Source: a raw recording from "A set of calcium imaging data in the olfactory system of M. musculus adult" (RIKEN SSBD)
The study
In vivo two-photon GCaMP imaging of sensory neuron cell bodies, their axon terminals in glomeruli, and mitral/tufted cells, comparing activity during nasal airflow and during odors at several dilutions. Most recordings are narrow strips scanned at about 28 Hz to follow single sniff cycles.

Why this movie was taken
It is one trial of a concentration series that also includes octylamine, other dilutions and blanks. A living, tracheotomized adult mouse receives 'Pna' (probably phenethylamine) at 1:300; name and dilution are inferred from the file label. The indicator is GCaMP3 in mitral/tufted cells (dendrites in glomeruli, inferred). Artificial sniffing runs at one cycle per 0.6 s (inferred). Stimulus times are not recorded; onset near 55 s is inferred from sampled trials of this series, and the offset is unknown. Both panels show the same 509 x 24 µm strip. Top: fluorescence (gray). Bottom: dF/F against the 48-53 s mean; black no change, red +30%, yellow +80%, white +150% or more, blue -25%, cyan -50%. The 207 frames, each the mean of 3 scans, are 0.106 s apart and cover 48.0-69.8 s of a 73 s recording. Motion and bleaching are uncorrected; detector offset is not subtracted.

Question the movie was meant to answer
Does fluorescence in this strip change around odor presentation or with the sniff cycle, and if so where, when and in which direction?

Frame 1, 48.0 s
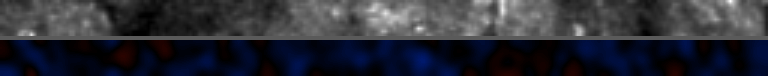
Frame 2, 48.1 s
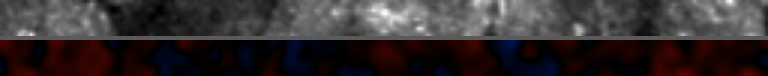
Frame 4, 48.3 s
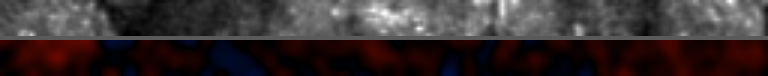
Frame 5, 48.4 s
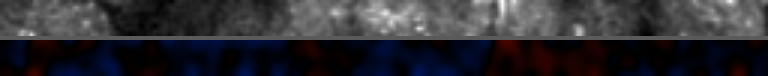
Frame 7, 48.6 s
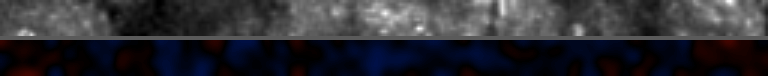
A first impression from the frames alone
The odor-responsive glomerulus follows sniffs strongly only in odor, while airflow-following neuropil responds little or late to odor. Seen: before and after odor the responding glomerulus shows only about 1-2% rhythm, against about 5% in the center and ends. During odor it swings widely with every sniff, and the kymograph shows this from the first to the last odor cycle. Inference: airflow sensitivity and odor sensitivity may be distributed differently across receptor types, so sniff timing in air and odor identity would travel partly through different glomeruli. Weak mechanosensitivity of this receptor's neurons could cause it, as could tonic presynaptic inhibition that only strong odor input overcomes.

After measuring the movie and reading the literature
Odor-responsive glomerulus also follows plain airflow
In one mouse's smell-processing center, the spot answering one odor seemed almost blind to plain airflow, but part of that weakness comes from background light in a dim spot, and two of the three spots that follow airflow best answer strongly to another odor.

What could not be tested comes first: the detector offset is not recorded, sensory terminals were not imaged and airflow was not varied. The cause of the pattern is therefore inferred.

Artificial sniffing moves air through this mouse's nose 1.67 times a second, and output-cell dendrites in much of the strip brighten with each cycle even without odor. The first reader noticed that the glomerulus answering phenethylamine barely does so in plain air, yet swings widely in odor.

The pixels agree. Its rhythm is 1.6% before odor, 10.9% during and 1.1% after, while the left end, center and right end carry about 5% before. It is above the noise floor, and movement and spill-over are negligible. The weak air rhythm recurs in 5 of 5 trials; the jump appears in 2 of 2 phenethylamine trials and not in the blank.

The size of the deficit depends on processing. dF/F was computed without subtracting the detector offset, and this glomerulus is dim. I bracketed the zero between a noise-variance estimate and the neighbouring dark gap. Relative to its own light it then follows air at 3.5-8.5%, against 6-13% in air-following tissue. One third becomes between about half and four fifths. The deficit shrinks but never vanishes, and the gap may over-correct. The odor jump survives correction, at two- to fourfold. Averaging three scans lowers every rhythm by the same 5%, so it cannot create the difference. The excerpt starts at 48 s, so earlier air-only cycles were not seen.

The broader reading holds less well. 'Airflow-following tissue responds little to odor' is true for phenethylamine, but under octylamine 2 of 3 zones respond strongly (left +26-30%, center +65-73%). The right end stays weak during both odors and responds strongly just after phenethylamine ends. Air timing and odor identity thus share at least two of these zones.

Airflow patchiness itself is real here: two bright zones follow air at only 0.1-0.4 of the others at any offset, yet rise 35% and 67% to octylamine in 2 of 2 trials. Air and odor maps show no reliable correlation, but one strip is too small to prove independence.

Receptor-dependent mechanosensitivity is the natural cause, untested. Presynaptic inhibition is also untested.

The nearest paper opened, PMC13116878, says that airflow drives about half of glomeruli at the sensory-axon level, with differing amplitudes, and that airflow-responsive mitral dendrites reach about 80%; it cites the likely source, Iwata and colleagues 2017, which could not be opened. I rate this as a true observation, inflated by background, of a known kind; only this glomerulus's numbers are new.

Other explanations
1. Moderately weak mechanosensitivity of this receptor's neurons (about 50% as a real contributor, 15% as the main cause). For: a residual deficit of 12-57% in 5 of 5 trials. Against: two other zones are far weaker followers (px 280-350 ratio 0.24-0.40; px 505-560 ratio 0.12-0.27, any offset). Needs terminal imaging; untested.
2. Tonic presynaptic inhibition overcome only by strong input (about 5%). Untested: no terminals, no blockers. Weakly against: octylamine raises the glomerulus by only 11-13% yet already increases its rhythm (4.3-5.1%), graded rather than gated.
3. Movement or haze (about 3%). Against: tiny rhythmic shift, rhythm-free gap. The blank trial has a larger rhythmic shift (0.022 px), still small.
4. GCaMP3 nonlinearity at low resting calcium (about 25% as contributor). Untested.

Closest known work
Nearest opened: PMC13116878 (passages and discussion). Same: airflow drive differs between glomeruli. Differs: resting maps, no sniff-by-sniff air-versus-odor comparison. Left as new: only this glomerulus's numbers.
PMC7378796 (passages): baseline sniff-locking in sensory terminals and mitral and tufted cells, variable. Differs: no glomerulus-by-glomerulus air-versus-odor comparison in the passages read.
PMC6597857 (passages): 9.5% of superficial tufted and 0 of 89 mitral cells responded to clean air, though odors evoked inhalation-linked responses. Differs: cell bodies, GCaMP6f.
PMC3610170 (passages): bulb activity follows sniffing without odor. Differs: GCaMP2.
PMC4299258 and PMC2227320 (believed to be Connelly 2015 and Grosmaitre 2007): tried, not openable; known only from titles in reference lists.

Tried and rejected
- Movement, haze and noise as the source of the rhythm.
- Air-odor map correlation: block-wise p values of 0.006 (Pna 1:300, raw) and 0.01-0.04 (octylamine, gap-corrected, negative) ignore neighbouring-pixel dependence; with circular shifts none remains (p 0.27-0.96). With about eight zones this test is weak and cannot show independence.
- A single offset: noise variance and dark gap disagree. Gap position also matters: 7.7-9.8% at three positions beside the glomerulus, 13-16% with the second gap, which has its own rhythm and over-corrects.
- Not pursued: after octylamine the air rhythm roughly halves in left (4.8 to 2.4%) and center (5.0 to 2.4%), not in the Pna glomerulus (1.9 to 1.9%).
- One test script stopped on an error after printing its first part and was completed in a check.

